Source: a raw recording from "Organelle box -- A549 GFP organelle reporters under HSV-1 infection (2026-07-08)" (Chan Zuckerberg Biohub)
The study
Live A549 human lung adenocarcinoma cells, each well carrying one GFP-tagged organelle marker, were left uninfected or infected with mCherry-tagged herpes simplex virus 1 (HSV-1) at MOI 3 and imaged on a spinning-disk confocal.

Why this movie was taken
It is one of 32 infected fields (wells B2, C2) with this marker, alongside 18 uninfected fields (A2, D2). It was not chosen for what it shows and may be uneventful. Top left: GFP-TOMM20, mitochondrial outer membrane, as a maximum projection that may not span the whole cell depth. Top right: label-free phase reconstructed from brightfield, one plane. Bottom left: viral mCherry, which fills infected cells, one plane. Bottom right: Hoechst (DNA), one plane. Seven frames, at 0, 3, 6, 9, 12, 15 and 18 h after virus was added; 0.351 µm per pixel. Cells can move, divide or detach unseen between frames. Fluorescence is shown at gamma 0.7 with fixed contrast; the brightest parts can saturate. Bleaching, drift and focus are uncorrected. Fields of one well may overlap and are not independent replicates.

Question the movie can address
Do the mitochondrial marker, cell shape, nuclear DNA stain and viral mCherry signal change over 18 h after virus addition, and if so when and in which cells?

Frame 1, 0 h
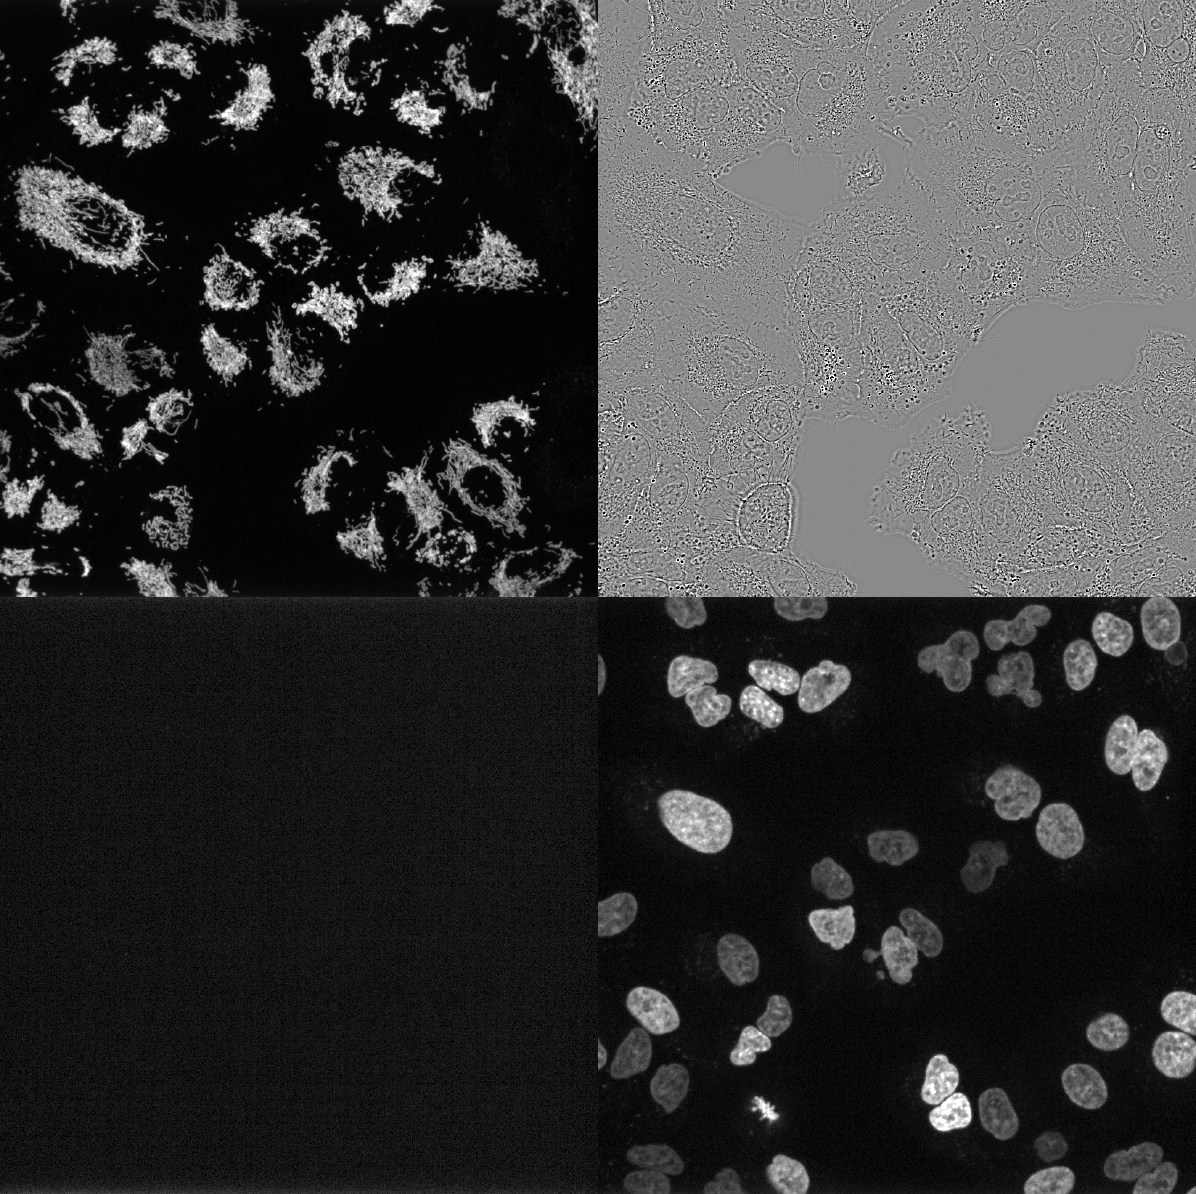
These A549 cells are an adherent epithelial sheet about to be challenged by HSV-1, and at 0 h they still look like a healthy, growing culture. TOMM20 is a receptor of the import complex in the mitochondrial outer membrane, so its GFP tag outlines the organelles that supply ATP and host innate antiviral signalling. Here they form dense tubular networks, often crescents on one side of the nucleus, with finer tubules reaching outward, probably along microtubules.

The cells lie flat and spread, with thin margins bordering open gaps. Most nuclei are in interphase, with textured chromatin; several are lobed, and one large cell has an outsized nucleus, probably polyploid. One rounded cell at the edge of a gap is in mitosis, its chromosomes condensed into a compact, irregular cluster with mitochondria around it, so the cell cycle is running.

From other work, HSV-1 capsids travel along microtubules to nuclear pores and release DNA into the nucleus, where viral genes are expressed in a cascade. At MOI 3, Poisson statistics predict that about 95% of cells receive infectious virus. No cell shows mCherry above background, as expected before viral expression; this cannot reveal which cells virus has already entered. The test is whether mitochondria, shape and chromatin change as mCherry appears.

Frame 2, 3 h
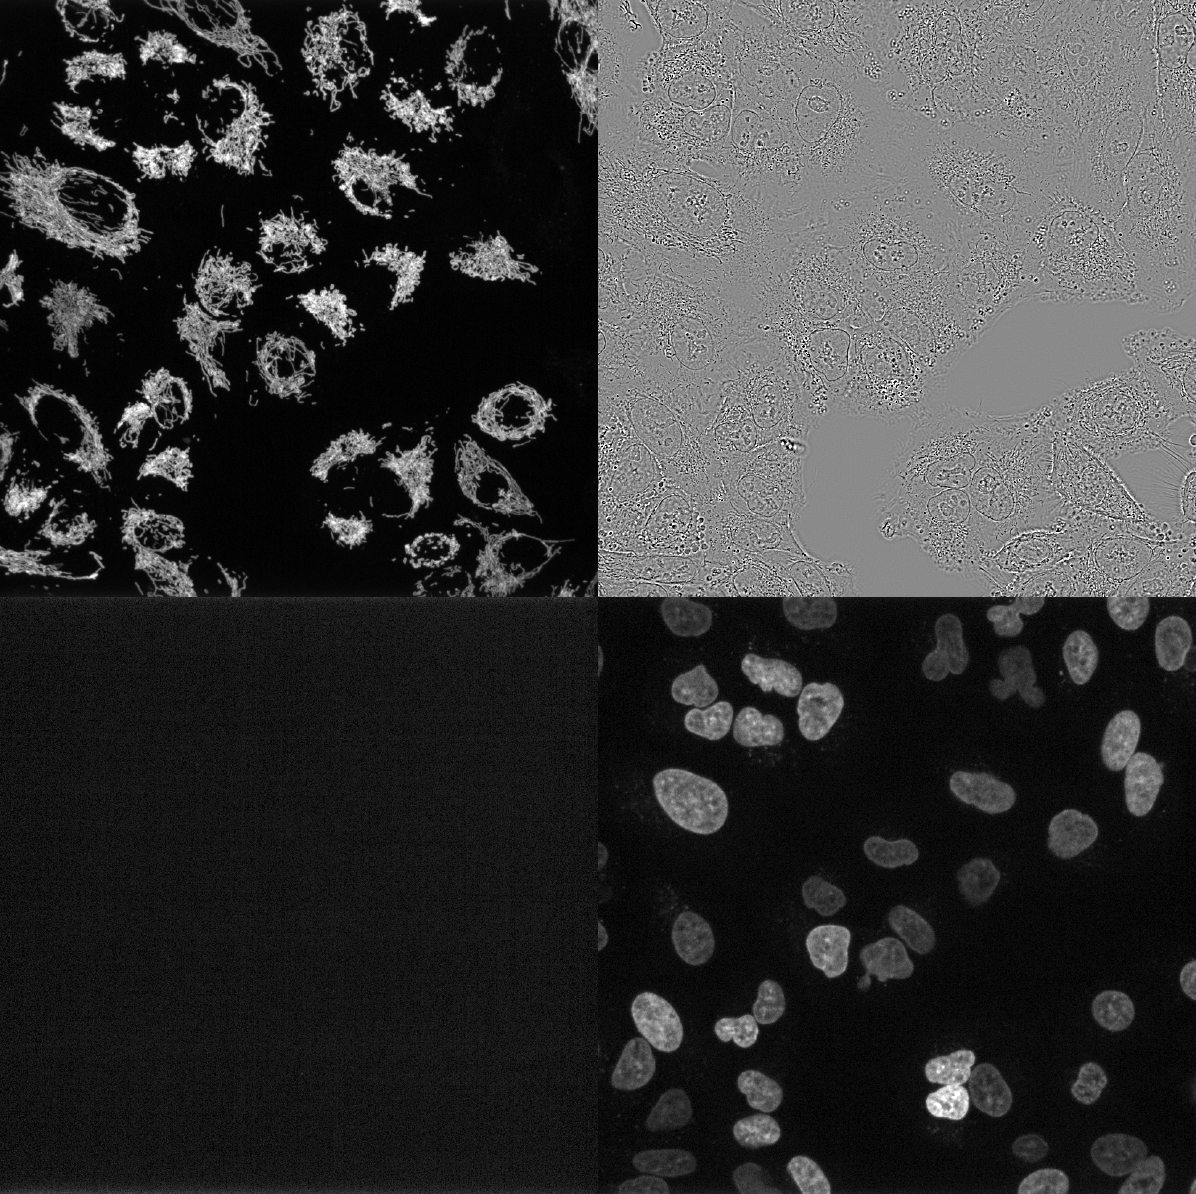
The cells are still behaving like a healthy culture, and viral protein remains undetected: mCherry is at background in every cell. Three hours covers entry and immediate-early transcription in other HSV-1 studies, so infection may be under way below detection.

The mitotic cell at the gap edge has apparently completed division. Two small interphase-like nuclei now lie where its condensed chromosomes were, each with its own mitochondria, and the cells there have flattened. Cells have also spread over the small upper gap, while at the lower right some have pulled apart, leaving a tapered cell and a rounded edge with thin retraction fibres. This mix fits ordinary motility; one local retraction does not establish a viral effect.

Mitochondria remain tubular, and in several cells, including the giant one, tubules look longer and more separated, some encircling the nucleus. Cell spreading or a shift towards fusion could explain this, but focus may contribute. I see no widespread fragmentation, and most interphase chromatin keeps its texture.

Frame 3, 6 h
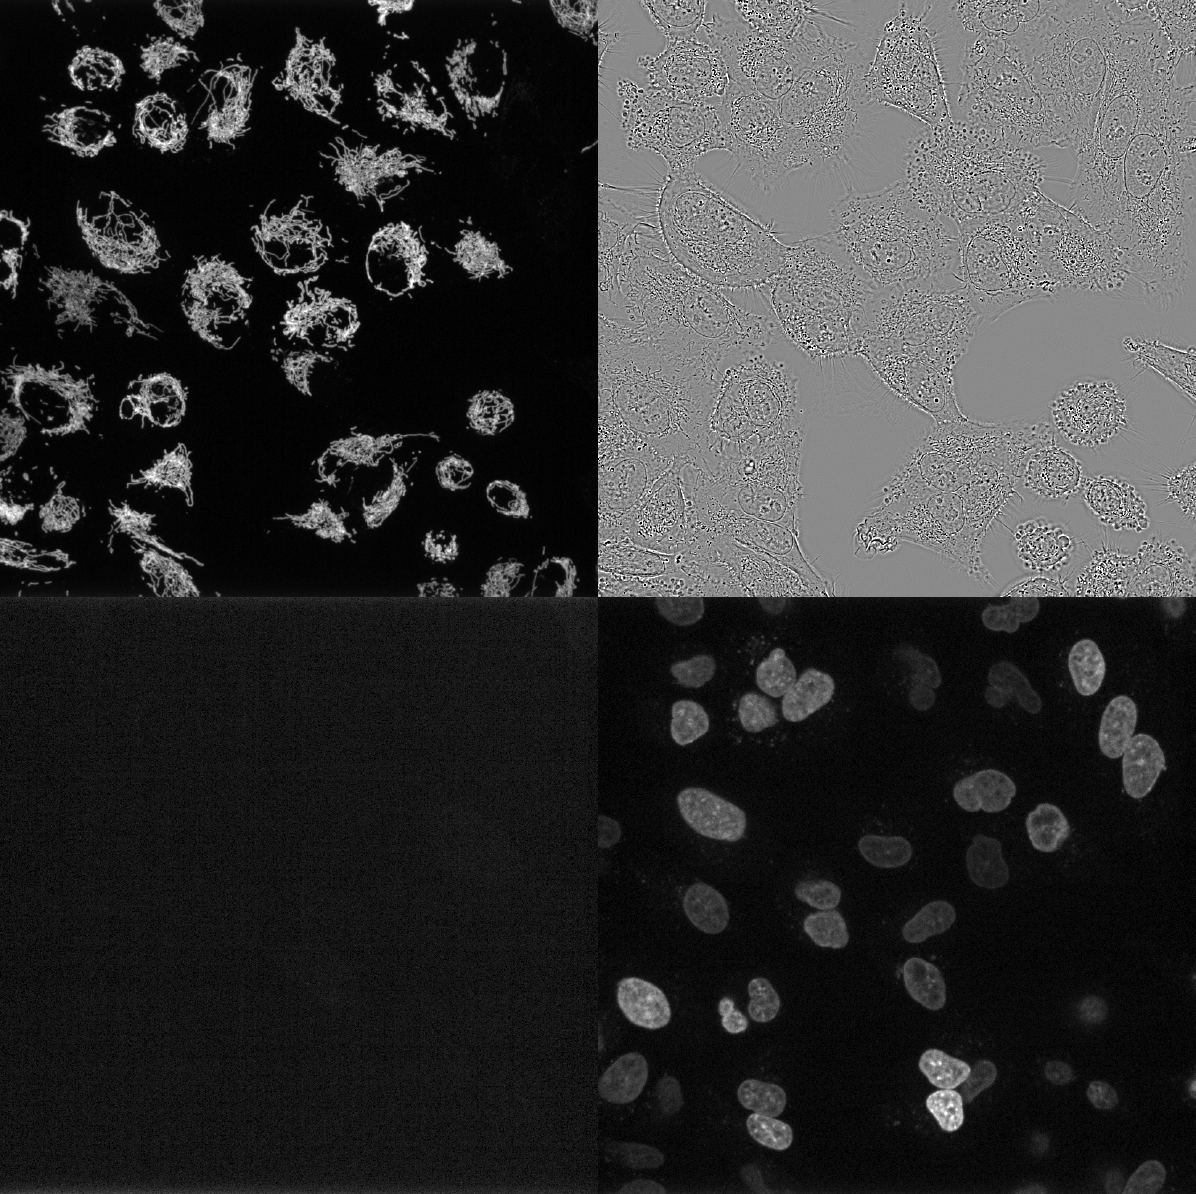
The sheet is now losing its spread shape, while viral mCherry is at most a trace. At the lower right, where cells were already parting at 3 h, a cluster has rounded into compact, granular bodies. Elsewhere cells have contracted, the giant one included, leaving arched edges, retraction fibres and wider gaps. Cell cover has fallen from about 87% to 81%, whereas in two uninfected fields it rose from 72% and 85% to 89% and 95%. Exposure to the inoculum, rather than imaging, is therefore the likely cause, and the 3 h retraction may have been its start.

The rounded cells show no condensed chromosomes, so division is unlikely. In other work, HSV-1 rounds cells by weakening adhesions and remodelling actin. The first hints of mCherry lie in about three spread cells, not in the rounded ones, so early viral proteins below detection may act there.

Mitochondria have drawn inward, forming cages around many nuclei. Their tubules are longer and better joined: free ends per tubule length are about a quarter lower than at 0 h, against 3–8% in the uninfected fields. One rounded cell is different, starting to bleb with short mitochondrial pieces, but its mitochondria were already short at 0 h.

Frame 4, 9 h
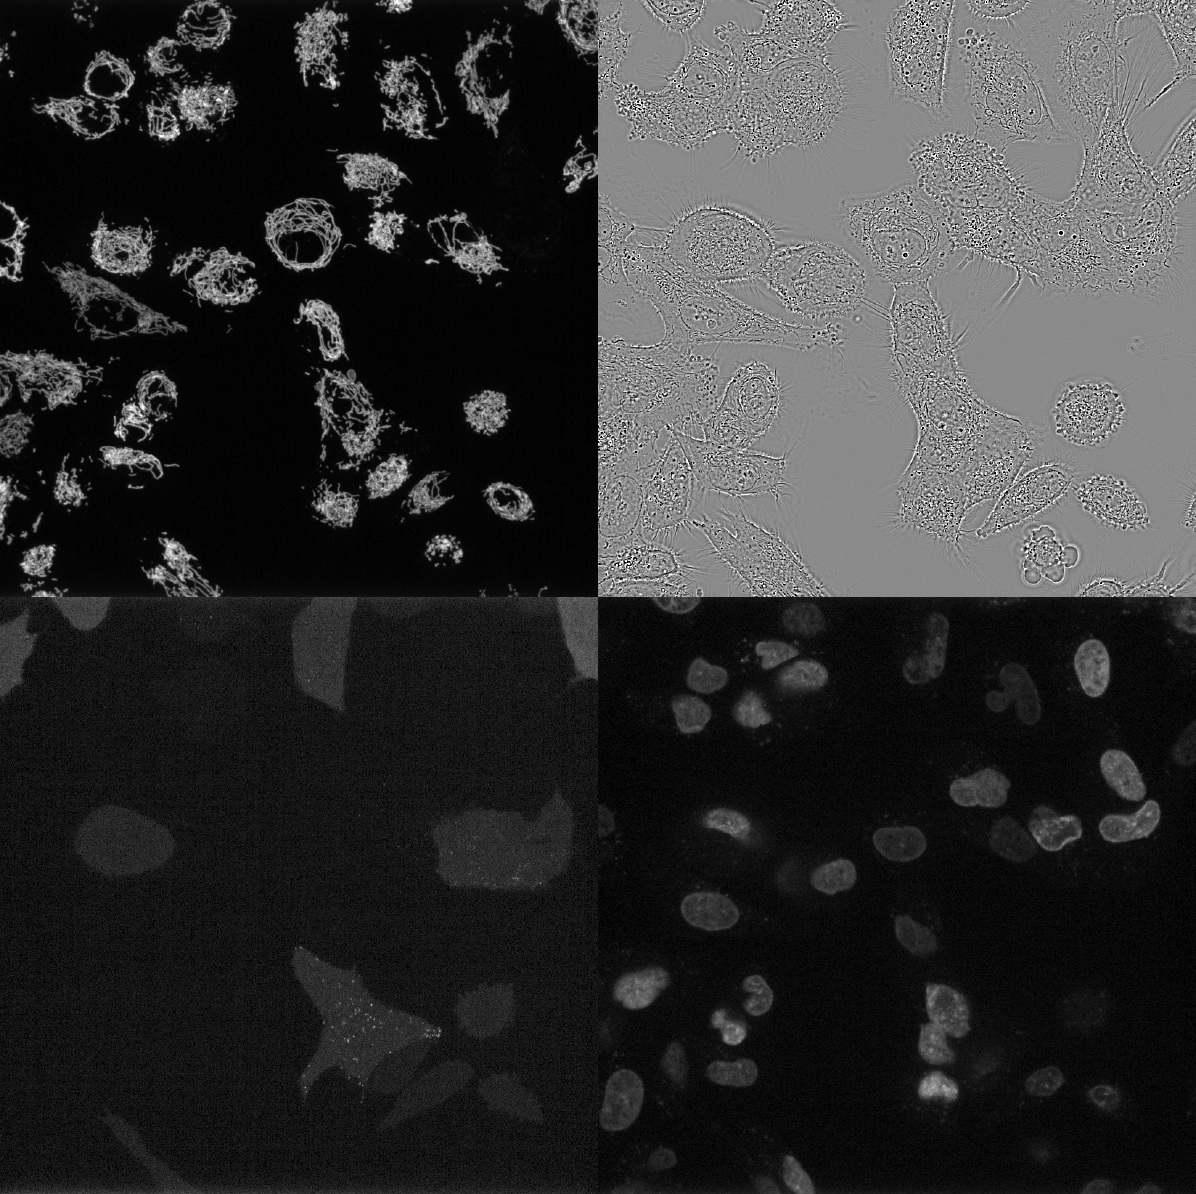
HSV-1 gene expression is now plainly detectable: weak viral mCherry fills a minority of cells, including the giant cell and several at the lower right. Most cells remain dark, probably because onset is staggered; in another mCherry HSV-1 study it varied by more than 3 h between cells (PMC5671993).

Some neighbours have probably fused. At the right, one even mCherry outline encloses two nuclei, one from a TOMM20-GFP cell and one from a neighbour with almost no GFP, whose side still lacks labelled mitochondria. An angular outline beside the lower-right cluster also encloses two nuclei, which apparently lay in separate cells at 6 h; it holds bright puncta, possibly viral assemblies or vesicles.

The other cells that rounded by 6 h are now positive, one re-spread into a spindle, which supports early infection as the cause. The exception blebs without mCherry, and its mitochondria were short at 0 h, so its decline probably began before infection could act.

Mitochondria in the giant cell have condensed beside the nucleus, and the angular outline has shorter pieces, whereas a dark neighbour keeps long perinuclear tubules. The two right-hand nuclei have brighter rims, compatible with viral replication compartments displacing chromatin, though folding or focus could contribute.

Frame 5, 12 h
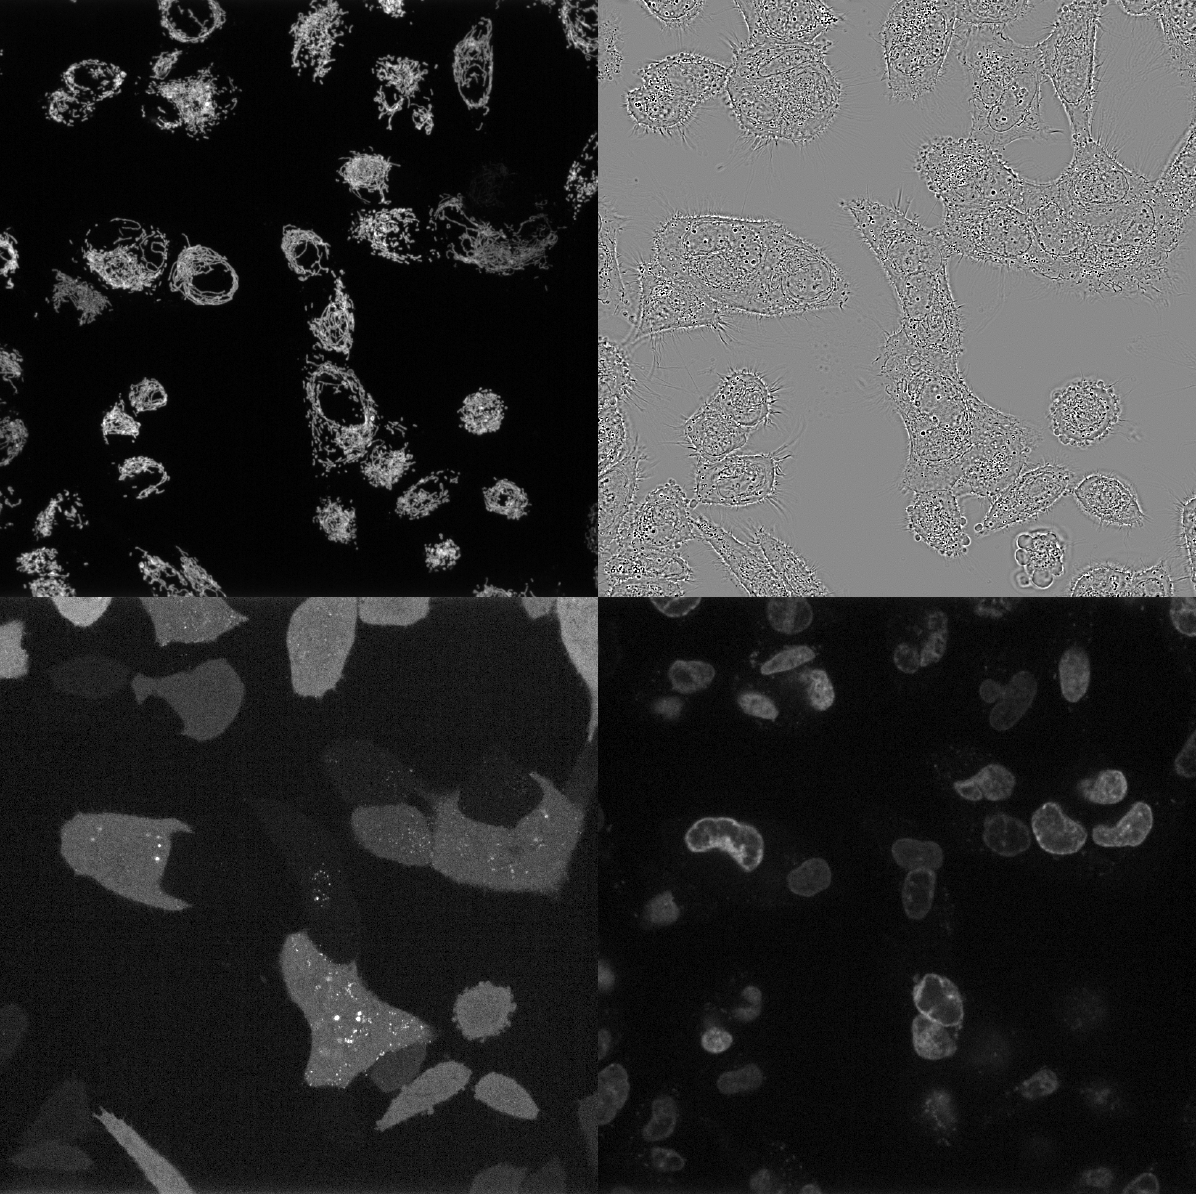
HSV-1 gene expression has accelerated: most cells positive at 9 h have brightened, and others have crossed the detection threshold. Dark and faint cells still border bright ones, so onset is staggered; differing virus dose or cell state could explain this.

The right-hand outline is now mixing its contents. TOMM20-GFP mitochondria have spread around the nucleus that had almost none, while those on the donor side have dimmed, the pattern expected if two cells fused and their mitochondria exchanged membrane. Above the angular outline, two cells separate at 9 h now share one faint mCherry outline, though their mitochondria remain in two clusters.

Viral replication is probably reorganising nuclei. The upper nucleus of the angular outline, evenly textured at 9 h, has a bright DNA rim around a dim interior; the giant cell's bent nucleus shows similar margination, and one right-hand nucleus has rounded and kept its rim.

Mitochondria encircle the angular outline's nucleus, with short pieces beyond, and several other positive cells show fragments. The giant cell's dark neighbour keeps long tubules, so fragmentation tends to track viral expression. Another cell blebs with short mitochondria while barely above background, so early infection is possible there. The angular outline's mCherry puncta have grown.

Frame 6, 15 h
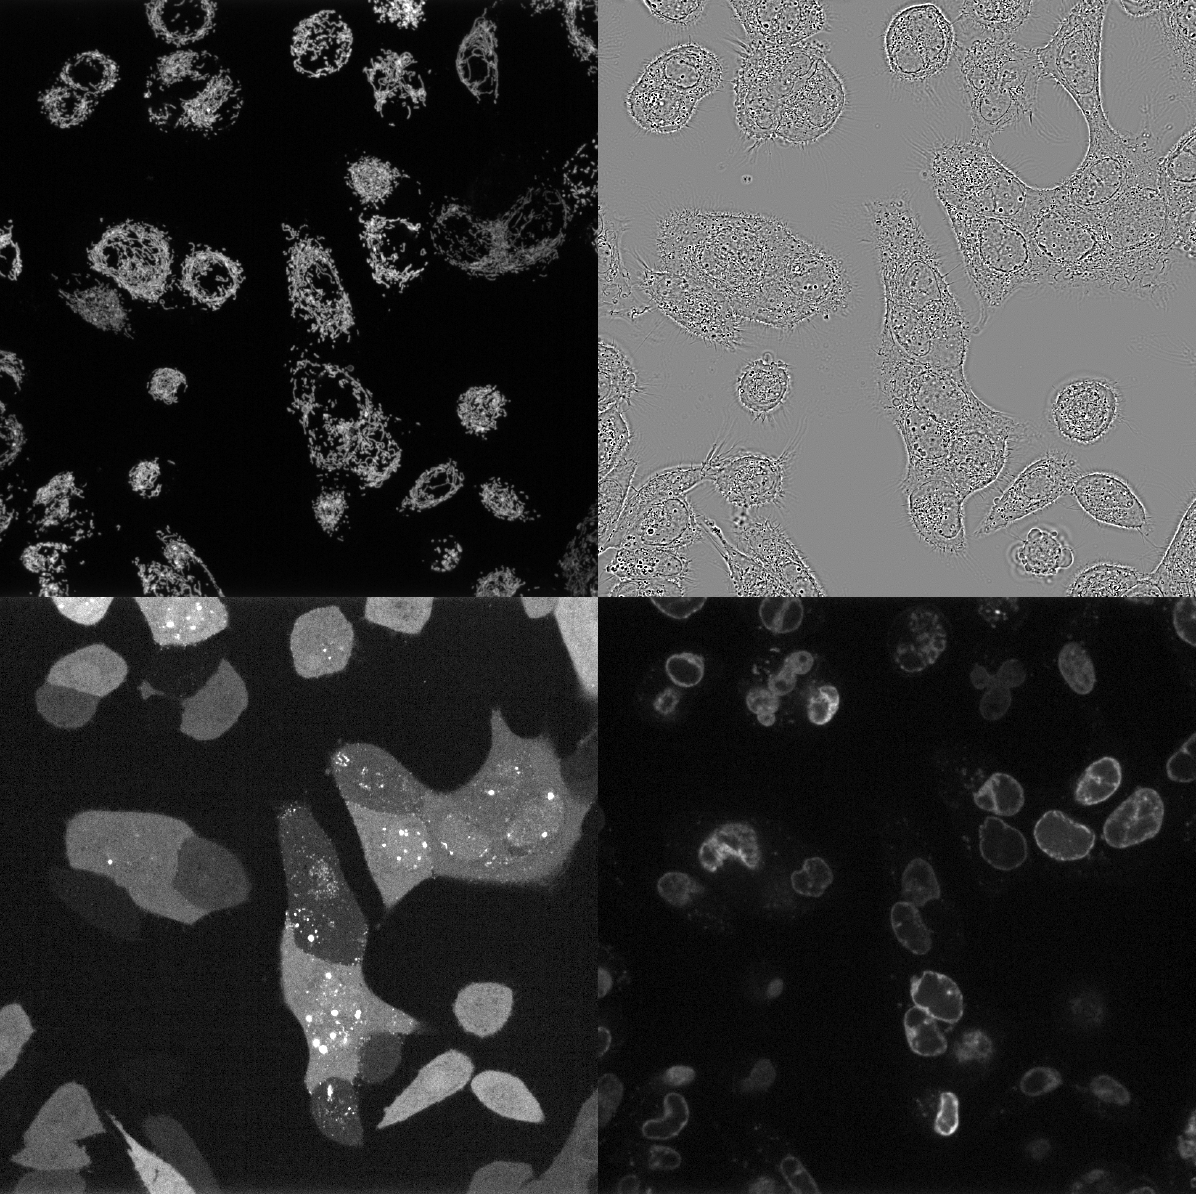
HSV-1 expression has spread to most cells, and late-onset cells now follow the path of the early ones. The giant cell's dark neighbour has turned positive; its long mitochondrial tubules have become a perinuclear ring of shorter pieces, and its nucleus has gained a DNA rim. This within-cell change strengthens the link between infection and fragmentation, though cause is unproven.

The cell that was blebbing below the angular outline is now smooth-edged and clearly mCherry-positive, with puncta and a bright-rimmed nucleus, so its blebbing probably reflected infection. The other blebbing cell stays dark, and another dark cell at the lower left has rounded up.

At the right, nuclei look larger and rounder, with DNA rims around dim interiors, as expected if replication compartments are pushing host chromatin outward. Labelled mitochondria now surround both nuclei of the fused outline at similar brightness. In the elongated outline above the angular one, the two mitochondrial clusters have become one mass around both nuclei, so this pair has probably fused too. Sharp mCherry steps between many other touching cells show that fusion is local. mCherry puncta have enlarged in the angular outline and appeared in more cells, possibly through aggregation or vesicle uptake.

